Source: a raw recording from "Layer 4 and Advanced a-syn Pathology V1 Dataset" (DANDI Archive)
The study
Alpha-synuclein preformed fibrils, which seed Lewy-like aggregates, were injected into mouse primary visual cortex (V1), and neuronal calcium was imaged there in vivo in layer 4 (3-6 months after injection) and, in another mouse line, at an advanced stage of pathology.

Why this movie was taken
It is one of many runs in the collection, a spontaneous activity run in live Scnn1a-Cre:GCaMP8s mouse 1149, 4 months after injection. The file does not say whether this mouse got fibrils or was a control. Two-photon imaging of GCaMP8s, a calcium indicator mainly in layer 4 excitatory neurons that brightens when they fire; it does not label aggregates. Left: fluorescence, fixed contrast. Right: same field, rise above each pixel's 30th percentile in this clip, black 0% to white +129%; fine speckle is noise, embossed edges are tissue motion. Steady brightness therefore does not show on the right. The clip covers 59.6 s of a longer run: 150 frames, each averaging 4 raw frames taken at 10 Hz (about 0.4 s per frame), so brief events are blurred. Frames were rigidly aligned; bleaching was not corrected. Scale not recorded; orientation may be rotated or mirrored. No stimulus is listed.

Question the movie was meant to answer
Which cells in this field change in calcium signal during spontaneous activity, when, and how are those changes distributed in space and time?

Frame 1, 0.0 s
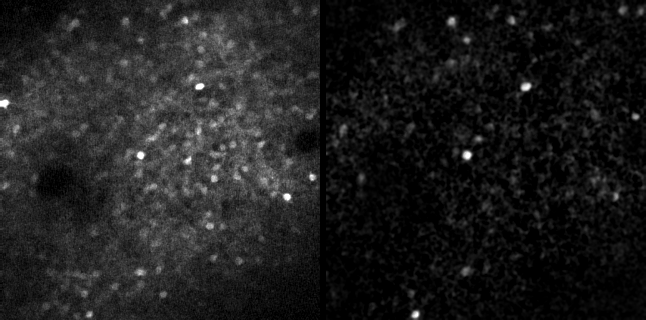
The tissue is primary visual cortex in a live mouse, where layer 4 excitatory neurons receive thalamic input and excite one another under local inhibition. When one fires, voltage-gated channels admit calcium, which GCaMP8s binds and brightens; pumps and exchangers then clear it. With no stimulus listed, spikes probably reflect ongoing thalamic and recurrent cortical drive, shaped by arousal. The run asks which cells join in and whether they do so together; the larger study asks whether alpha-synuclein aggregates alter this, though this mouse's treatment is unknown.

At the start, activity is sparse. Many small round somata sit in a diffuse haze, probably dendrites, axons and out-of-focus cells, and two dark, unlabelled patches are probably blood vessels. Only a few well-separated neurons stand strongly above their own baseline: two in the densely labelled centre, the upper one and its neighbour beyond, and one at the far margin, with several weaker cells scattered around. They share this 0.4 s window without forming a cluster, and one frame cannot show whether their calcium is rising or decaying. Other neurons, including one near a vessel, glow brightly yet show little rise, so high resting fluorescence, from strong expression or sustained calcium, must be kept apart from a new firing event.

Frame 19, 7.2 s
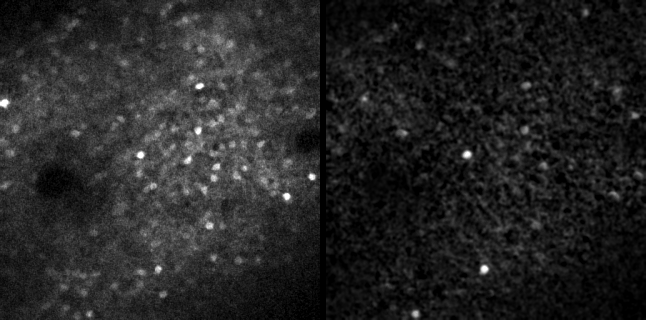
Activity passes between scattered neurons, each on its own schedule, rather than sweeping through the layer as a shared wave. One central neuron stays strongly above its baseline at every sampled moment. GCaMP8s signals from isolated spikes usually fade within about a second, so this cell is probably firing repeatedly, although slow calcium clearance would look similar. The upper central neuron loses more than half its rise over the 7 s, but not smoothly: it falls by 3.2 s, recovers at about 3.6 and 5.2 s, then falls again, which fits repeated, waning spike trains rather than one decaying transient. Several weaker cells beyond it fade.

Others join in. A neuron between the two central cells rises by 1.2 s and stays moderately raised, while one near the smaller vessel, already raised at the start, strengthens from 1.2 to 6.0 s, then drops. A lower neuron, quiet at 4.8 s, turns on at 5.6 s, dips, and is brighter still at 7.2 s, as two successive bursts would do. The neuron at the far margin dims by 2.4 s and recovers by 4.8 s, suggesting a second burst. Its neighbours mostly stay quiet, consistent with sparse recruitment, probably limited by inhibition.

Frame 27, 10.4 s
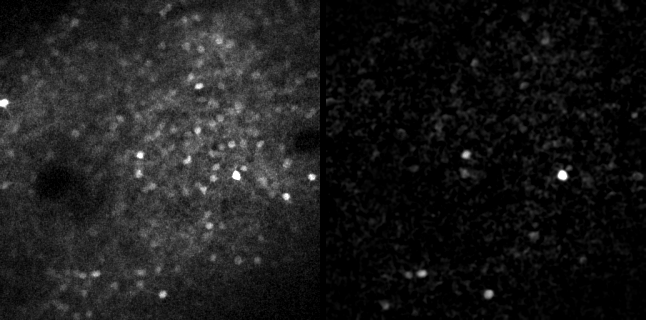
A new set of neurons takes over, and one fires strongly enough to reveal what may be its own process. This neuron, on the smaller-vessel side of the dense centre, is at baseline at 7.6 s, shows a ring-shaped rise at 8.4 s, and is near the display limit from 8.8 to 10.4 s. The ring fits an indicator filling cytoplasm around a dimmer nucleus. Its persistence suggests a sustained spike train. A thin curved streak runs from the soma toward a patch of raised neuropil from 8.4 to 9.2 s, then fades while the soma stays bright. It is probably a dendrite or axon, as thin processes clear calcium faster than somata. The patch began brightening at 7.6 s, before the soma, so other cells' neurites may contribute.

The lower neuron active at 7.2 s fades by 9.2 s as a nearby one switches on, peaking around 8.8 to 9.2 s. A close pair joins by 9.2 s, hinting at local shared input. The persistent central neuron weakens but stays raised.

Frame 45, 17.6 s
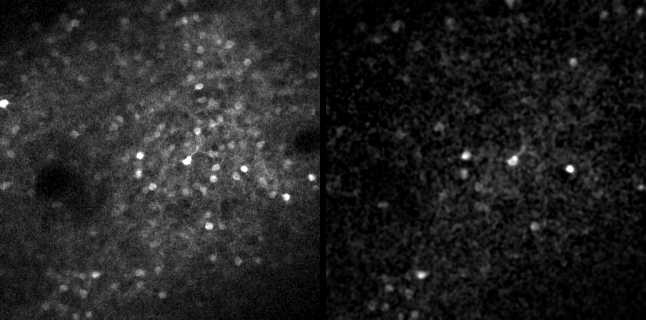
Activity passes between close neighbours, so nearby layer 4 cells need not fire together. The strongly firing neuron on the smaller-vessel side decays over roughly 4 s, slow enough to suggest tapering spikes or slow calcium clearance. The small neuron touching it is only weakly raised until 14.0 s, then strengthens to a strong signal by 16.4 s. In the central pair, the lower cell peaks around 12.8 s and drops to about half of that by 17.6 s, while its persistent upper partner dips at 15.2 to 16.4 s and recovers. The lower-field pair also splits: one cell drops out by 11.6 s while the other keeps firing, weakening the earlier hint of shared input.

Neuropil near the upper edge brightens briefly at 11.6 s with a few somata, suggesting a brief local volley. By 17.6 s a central neuron, near baseline at 16.4 s, lights up along with a thin curved process, probably a dendrite filled with spike-driven calcium. The surrounding haze rises too, probably from wider neurite activity, though a slight focus shift could contribute.

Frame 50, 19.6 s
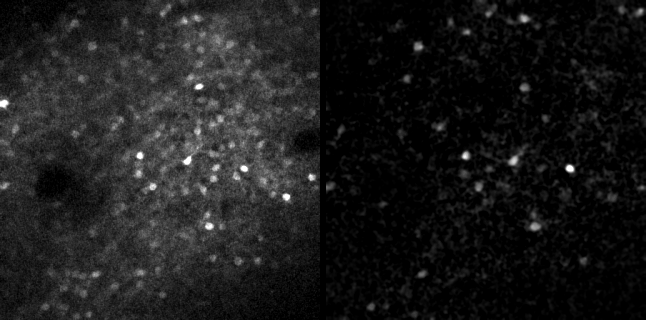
Brief bursts start and end in separate neurons while a few others keep firing. The central neuron with the thin process dims by 18.4 s, recovers slightly at 18.8 s, dips again, then brightens at 19.6 s with its process reappearing. The repeated pairing makes it more likely that the process belongs to this cell, probably a dendrite invaded by calcium during a second, weaker burst. The neurons flanking it stay strongly raised, suggesting sustained spike trains.

Around them, an upper neuron and one just below the flanking cell on the large-vessel side both rise at 18.0 s and peak at 18.4 s. Neither clears fully: by 19.6 s each still holds at least half its peak, longer than GCaMP8s would keep the signal of one short burst, so some spiking probably continues. A cell between the centre and the far flanking neuron flashes at 18.8 s and is nearly gone by 19.6 s. The shared timing of the first two may be coincidence.

The haze falls by 18.4 s and returns at 18.8 s with motion edges. A sideways shift can make such edges but cannot by itself brighten the whole field, so wider neurite activity or a small focus change must add to it.

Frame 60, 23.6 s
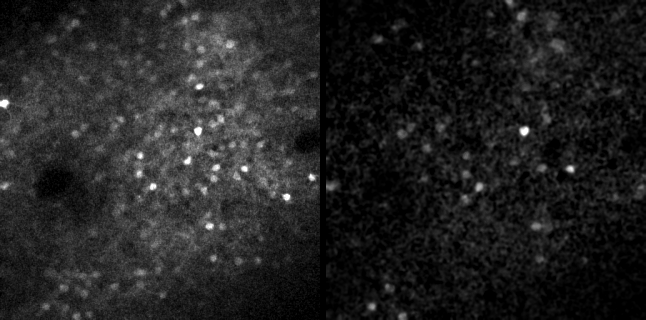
Firing shifts to a neuron between the upper cell and the process-bearing central cell. Its calcium first rises modestly at 20.8 to 21.2 s and falls back by 21.6 s, then climbs from 22.4 s to near the display limit by 23.2 s, where it stays at 23.6 s. The indicator's half-rise to a single spike takes only milliseconds (PMC10060165), so the second climb probably reflects spikes accumulating before they clear, after a separate weaker burst.

The neuron just below the flanking cell on the large-vessel side fires again, more strongly, peaking at 20.8 s and only partly decaying by 23.6 s. An upper central neuron brightens slightly alongside it, then weakens, perhaps briefly sharing drive. The process-bearing cell loses its streak by 20.4 s and decays after 20.8 s, while the vessel-side flanking cell also weakens. The far flanking neuron stays strongly raised, fitting a sustained train.

At 23.2 to 23.6 s neuropil brightens near the upper edge with a few somata, possibly another local volley, though the rise in haze across the wider field could be movement.

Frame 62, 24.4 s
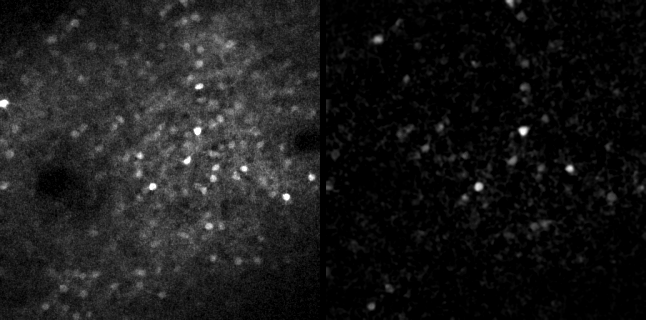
The burst neuron between the upper and process-bearing central cells stays near the display limit, so its calcium has not begun to clear visibly; it is probably still firing, though saturation could hide a small decline. The neuron just below the vessel-side flanking cell, partly decayed at 23.6 s, brightens again by 24.4 s, suggesting a third burst. The flanking cell itself drops from moderate to weak, another case of neighbours diverging.

A cell below the burst neuron climbs modestly, as does an outlying neuron toward the upper corner on the large-vessel side, while the upper central neuron only stays weakly raised. A cell at the lower margin goes quiet, while the far flanking neuron stays strongly raised.

The neuropil patch near the upper edge shrinks to a short streak at 24.0 s and is almost gone at 24.4 s, fitting a brief volley in thin processes. The wider haze also drops, while the strongest somata hold; that could be neuropil activity ending, but tissue movement remains plausible.

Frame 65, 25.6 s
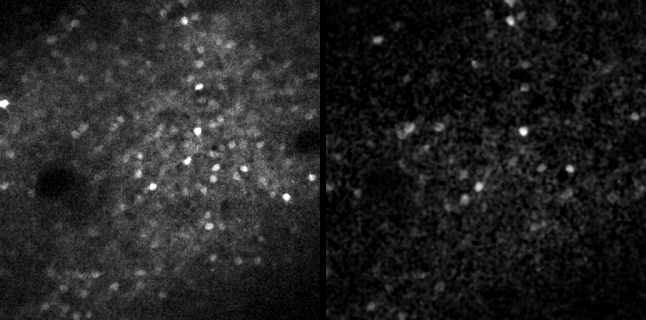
A neuron near the upper edge begins a burst while the cell beside it at the edge quiets, so firing again passes between neighbours. The newly active cell is silent at 24.8 s, weakly raised at 25.2 s and strong at 25.6 s, so most of its calcium enters within one 0.4 s step, as a tight cluster of spikes would produce.

Below the vessel-side flanking cell, the neuron in its third burst dips and nearly recovers, while its lower neighbour strengthens steadily. The neuron between the upper and process-bearing central cells stays near the display limit, so firing probably continues; the cell below it keeps most of its modest rise.

Near the large vessel, a close pair brightens by 25.6 s with ring-like outlines. Cytoplasmic calcium could explain this, but uneven edges leave movement possible.

Haze rises across the labelled tissue from 25.2 s, fitting widespread neurite activity, though a small focus shift could do the same. The vessel's darkness does not separate them, because the rise panel damps dim areas.

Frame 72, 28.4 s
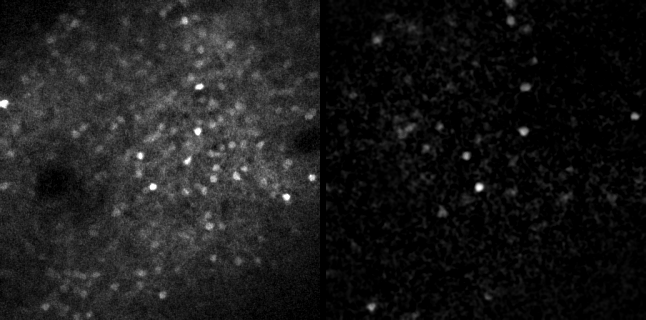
Firing changes hands again, and one long-lasting train ends. The far flanking neuron, strongly raised for many seconds, drops to moderate by 26.4 s and is weak by 28.4 s, so its spiking has probably stopped. The burst neuron between the upper and process-bearing cells holds until 26.8 s, then loses about a third of its rise by 28.4 s, slowly enough to suggest tapering spikes.

The neuron in its third burst instead returns near the display limit at 26.4 s and remains strong, while its lower neighbour goes quiet by 28.4 s. The vessel-side flanking cell just above them, nearly silent at 26.0 s, fires again at 26.4 s and stays raised. The neuron that dominated from 8.8 to 10.4 s also reappears, jumping to a moderate rise at 26.8 s and decaying within about 1.5 s. The upper central neuron climbs gradually to 27.6 s, and a neuron beside the far-side vessel bursts from 26.0 s, then declines by 28.4 s. A lower-margin cell fires only briefly around 27.2 s.

Haze peaks at 26.8 to 27.2 s, then collapses by 28.4 s while these somata stay bright, fitting a neuropil volley ending. The third-burst cell's dip at the haze peak, however, leaves a focus shift plausible.

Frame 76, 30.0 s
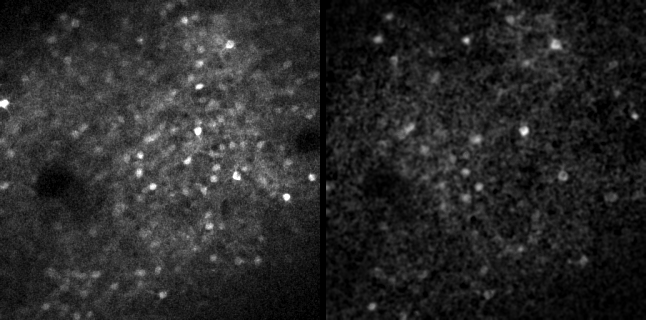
The layer shifts from a few cells tapering separately to a broader, nearly simultaneous recruitment at 30.0 s. Until 29.6 s, the third-burst cell and the flanking cell above it decline over more than a second, probably as their spiking wanes. Their lower neighbour fires again at 28.8 s and stays raised. The upper central neuron loses much of its calcium rise, while the cell above it switches on at 28.8 s and holds. One of the close pair near the large vessel strengthens by 29.2 s and stays raised.

Then, within one 0.4 s step, two neurons toward the upper edge and others in the centre brighten together. One, which shows a ring-shaped rise fitting cytoplasmic calcium around a dimmer nucleus, is the same neuron that began its strong burst with a ring at 8.4 s. A central neuron below the upper central cell, raised throughout, brightens too. Haze rises across the labelled tissue in the same step, suggesting shared cortical or thalamic drive reaching many neurites. A focus shift could lift the haze, but less easily explains such selective, strong somatic rises.

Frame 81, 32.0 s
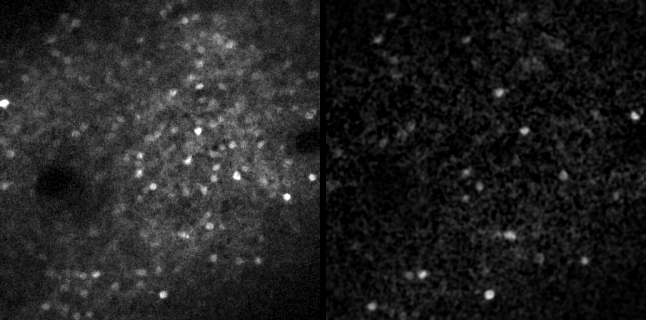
The near-simultaneous recruitment breaks up into separate trajectories, so any shared drive was brief and each cell then followed its own spiking. The two upper-edge neurons fade over about 1 to 2 s, and a central cell loses about half its rise by 30.8 s. The ring-shaped neuron instead keeps adding calcium, nears the display limit at 30.8 s as its dim centre fills in, then falls by more than half by 32.0 s, fitting a short burst. The persistently raised central neuron peaks at 30.4 to 30.8 s and declines.

New cells start at different times. A neuron beside the upper central cell, faint at 30.0 s, is well raised by 30.4 s; a thin streak toward the upper edge, clearest at 31.6 s, fades by 32.0 s while the soma stays bright, so it is probably a neurite clearing calcium faster. A lower-margin neuron climbs to a peak near 31.6 s, when the cell beside the far-side vessel strengthens. Neuropil brightens in upper and lower patches at 31.2 s; a soma in the lower patch lights up by 32.0 s, perhaps recruited by that local input.

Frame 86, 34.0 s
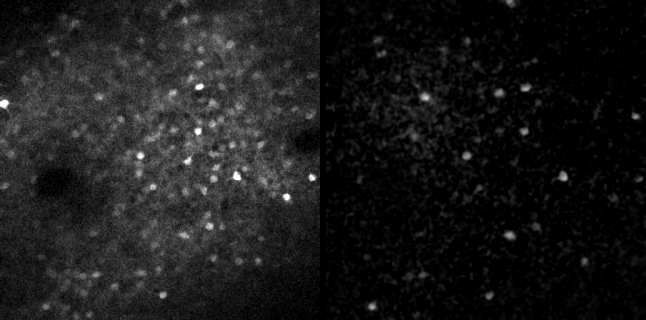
A second, looser recruitment begins near 33.2 s, and it draws on cells already seen firing. The upper central neuron of the opening frame, the long-persistent central neuron on the large-vessel side, and one farther out above the large vessel start brightening within about one sampling step, as does a cell at the upper edge. The streak-bearing neuron beside the upper central cell, dimming at 32.8 s, recovers with them. Brief shared drive could explain this, though chance overlap remains possible. The cells then diverge: the outlying neuron keeps building to 34.0 s, fitting continued spiking, while the vessel-side one levels off at 33.6 s as the cell just below it falls quiet.

Haze around the outlying neuron brightens at 34.0 s while the opposite side darkens. This may be local neurite activity, but a slight tilt in focus could also do it.

Older bursts end: the lower-margin neuron decays steadily over about 2 s, and the cell beside the far-side vessel, strongest at 32.8 s, halves by 34.0 s. The soma in the lower neuropil patch stays raised, outlasting that patch, so its firing probably continues without visible neuropil input.

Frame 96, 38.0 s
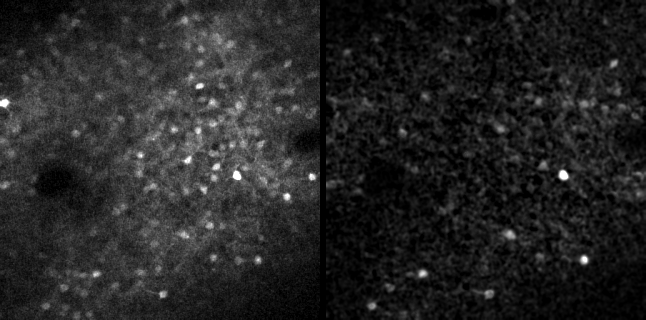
The 33.2 s recruitment dies away while a few neurons keep firing. The outlying, vessel-side and upper central members decline together and are weak by 36.8 s, so the drive they may have shared did not sustain firing. The neuron that fired with a ring at 8.4 and 30.0 s instead doubles its rise at 34.4 s, dips slightly, and climbs again to near the display limit at 37.2 to 38.0 s, fitting renewed spiking on top of an ongoing train. Its repeated bursts show that the changing active set includes returning members. A lower, far-side neuron switches on by 34.8 s and stays strongly raised, probably also from repeated spikes.

Toward the far upper corner, one cell bursts at 36.8 s and fades over the next second, with two weaker neighbours. At 38.0 s a lower-margin neuron brightens with a thin curved process reaching its soma, probably a dendrite or axon carrying spike-driven calcium.

Haze nearly vanishes at 36.0 s, then returns at 38.0 s with a row of weakly raised upper far-side cells. This suggests broader input, though a focus shift remains possible.

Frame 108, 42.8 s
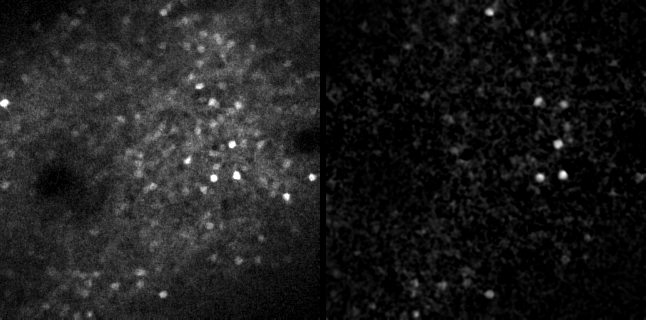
Firing concentrates in a small group of central neurons as the broader activity of 38.0 s dies away. The row of upper far-side cells weakens by 39.6 s, and the lower far-side neuron loses most of its calcium between 38.4 and 40.8 s, so its train has probably ended. The long-firing neuron on the far side of the dense centre stays near the display limit until 42.0 s and declines only slightly by 42.8 s, fitting continued spiking. An upper central neuron strengthens by 39.2 s, holds to 41.2 s, then decays. The process-bearing central neuron of 17.6 s fires again, peaking at 39.2 s.

Two quiet neurons beside the long-firing cell switch on in succession: the upper reaches the display limit at 41.6 s, the other only rises at 42.0 s. By 42.8 s the first is decaying while the second holds. Faint haze precedes them locally at 41.2 s, hinting at shared neurite input, though defocused cells could contribute.

The lower-margin neuron stays bright through 42.0 s, its process visible again at 40.4 to 41.2 s, then both dim, strengthening the case that they belong together.

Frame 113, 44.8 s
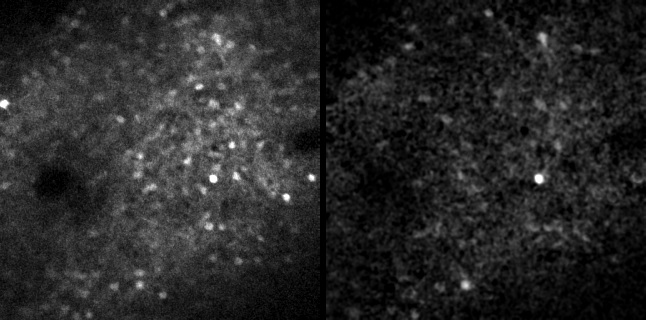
The central group breaks up into separate trajectories: one neuron starts a new burst as its neighbours wind down. The group's brightest member at 42.8 s, the long-firing cell, loses most of its rise by 44.4 s and is lost in the haze by 44.8 s, so its train has probably ended. The upper cell fades over the same 2 s. The middle cell drops quickly by 43.2 s and then holds at about half its earlier rise, probably with residual spikes. The neighbour toward the large-vessel side, only moderately raised until 44.0 s, jumps to near the display limit by 44.4 s and stays there. A thin streak leaves its soma at 44.4 s, probably a neurite carrying spike-driven calcium.

Near the lower margin, the earlier process-bearing neuron finishes fading as a nearby cell switches on abruptly at 44.0 s with its own brief streak. A soma and elongated neuropil patch near the upper edge brighten from 44.0 s.

Haze, low at 43.2 to 43.6 s, spreads by 44.8 s, fitting wider neurite activity, though an edged outline on a bright marginal cell keeps movement possible.

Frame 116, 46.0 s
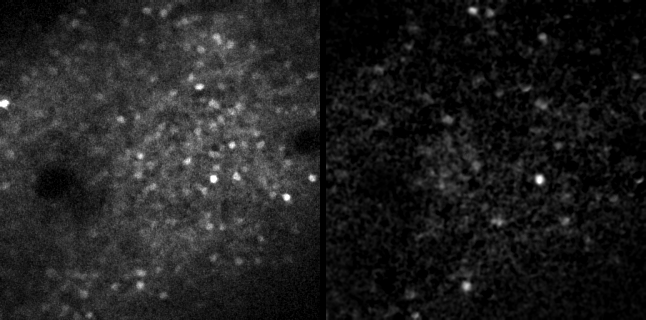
One central neuron sustains the strongest firing while most recruitment around it is weak and brief. It holds its calcium near the display limit from 44.8 to 46.0 s, probably through continued spiking, though saturation could hide a small decline. A faint streak beside its soma at 45.2 s is gone by 45.6 s, again fitting a neurite that clears calcium faster. Near the lower margin, the neuron that switched on at 44.0 s also stays well raised, dipping at 45.6 s and recovering by 46.0 s, which suggests renewed spikes.

At 45.2 s several scattered somata above the burst neuron brighten modestly together, and most fade within the next step or two. This may be a short shared input, but dark, edged outlines nearby mean movement could contribute. The soma near the upper edge decays as its elongated neuropil patch disappears, so that local volley is ending.

By 46.0 s a cell at the upper margin is strongly raised and two below the burst neuron brighten. Haze falls across most of the tissue but lingers on the large-vessel side of the dense centre, fitting local neurite activity or a slight tilt in focus.

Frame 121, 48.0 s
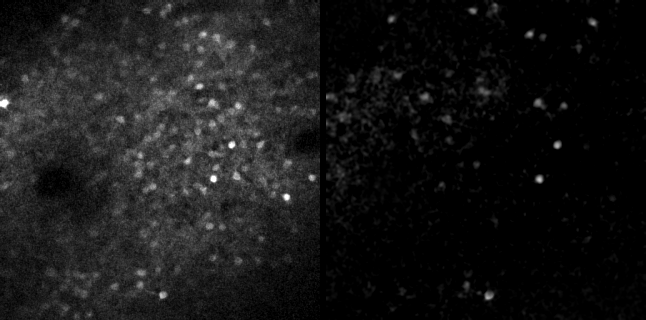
A short burst starts beside the ongoing one as the background collapses, so these two neurons' firing does not depend on widespread neuropil activity. The central burst neuron declines slowly from 46.0 to 48.0 s, with a small rebound at 47.2 s, probably through tapering spikes. Its neighbour toward the far-side vessel, the middle cell that burst at 41.6 s, rises again at 46.8 s, peaks at 47.2 s and is clearly decaying by 48.0 s, as expected for a brief cluster of spikes. The two weak cells below the burst neuron go quiet by 47.2 s.

Three widely spaced upper neurons switch on at 47.2 to 47.6 s and stay raised, hinting at shared drive, though chance overlap is possible. Near the lower margin, one cell fades to weak by 47.6 s before a neighbour switches on abruptly at 48.0 s with a faint streak at its soma. This is the earlier process-bearing cell firing again, and the streak meets the soma on the same side as before.

Haze persists mainly on the upper vessel side, fitting local neurite activity, but such a one-sided loss makes a tilt in focus at least as likely.

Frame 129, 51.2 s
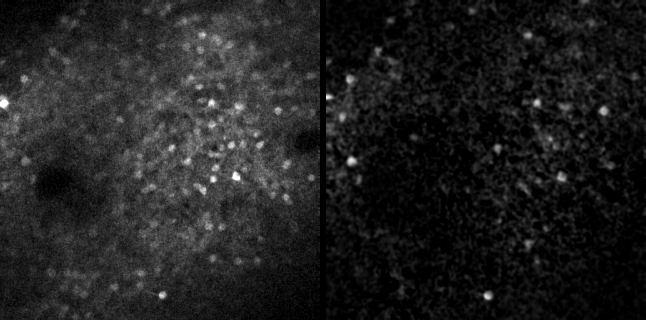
Firing moves from the central burst pair to the vessel-side margin, then widens by 51.2 s. The burst neuron and its neighbour toward the far-side vessel fade to weak by 49.2 s and linger faintly, fitting a few residual spikes or slow clearance. The upper central neuron instead peaks at 48.8 to 49.2 s with a short tapering process, probably a proximal dendrite, which is gone by 49.6 s while the soma stays raised.

Beyond the large vessel, margin neurons rise from 48.4 s and strengthen by 50.8 s with local haze, suggesting shared local drive. A central neuron near the fading pair builds from 50.8 s, and one toward the far-side vessel switches on abruptly at 51.2 s as haze spreads. That fits broader input, though a focus shift could add haze.

The lower-margin neuron stays raised, its process visible at 48.4 s. Two bright far-side neurons with no measurable rise keep dimming, to roughly half their earlier fluorescence by 51.2 s, while the somata around them stay sharp. That argues against local defocus and suggests that their usual high calcium, perhaps from tonic firing, is falling.

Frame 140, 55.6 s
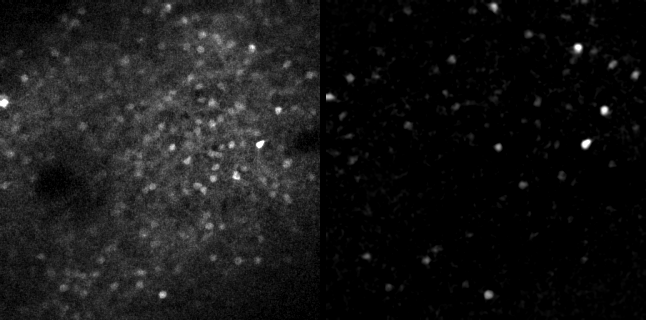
Firing shifts to three strongly active neurons on the far side of the labelled tissue as the broader activity from 51.2 s subsides. The neuron that switched on toward the far-side vessel climbs to near the display limit by 52.8 s and holds there, probably through repeated spikes. A cell nearer that vessel shows only a thin rise at 54.0 s but saturates by 54.4 s; its elongated outline may include a proximal dendrite. An upper neuron bursts at 52.8 s, loses half of that rise by 54.0 s, then fires more strongly at 54.8 s. The three thus start at different times and become strong together only by 54.8 s.

Older bursts taper separately. The central neuron stays high from 51.6 to 53.6 s and then decays, a lower one peaks at 52.8 to 53.2 s, and the vessel-side margin neurons fade by about 54 s. A lower-field cell flashes at 54.4 to 54.8 s and is weak by 55.6 s.

Haze falls sharply by 55.6 s while weakly raised somata remain distinct across the field. Waning neurite activity fits this, though a focus shift remains possible.

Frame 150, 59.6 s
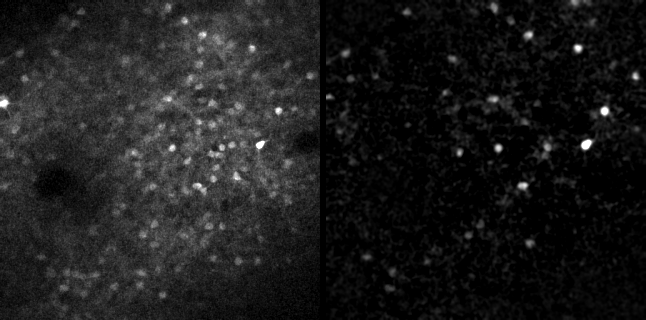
The three strongly active far-side neurons keep firing to the end as a late, scattered recruitment joins them. All dim at 56.0 to 56.8 s, as do weak cells and the haze, then recover by 57.6 to 58.4 s. The dips are unequal, from over a quarter of the rise in the upper cell to less in its partners, and larger than the lost haze explains, so a brief shared lull fits at least as well as a focus shift. The lower-margin neuron does not recover, so its burst has probably ended.

An upper neuron builds from 56.8 s, fitting accumulating spikes. Between 58.8 and 59.6 s, a central neuron and the cell below it strengthen while others nearby and lower down switch on. An upper central soma brightens with a thin oblique process, probably a dendrite filled with spike-driven calcium. A small central neuropil patch, faint since 57.6 s, hints at local input.

Over the minute, then, the layer shows sparse, staggered bursts and trains, with occasional loose co-recruitment and no travelling wave resolved at 0.4 s. Beneath them the haze waxes and wanes in step across the field about every 7 s. Without this mouse's treatment, that pattern cannot be linked to alpha-synuclein.

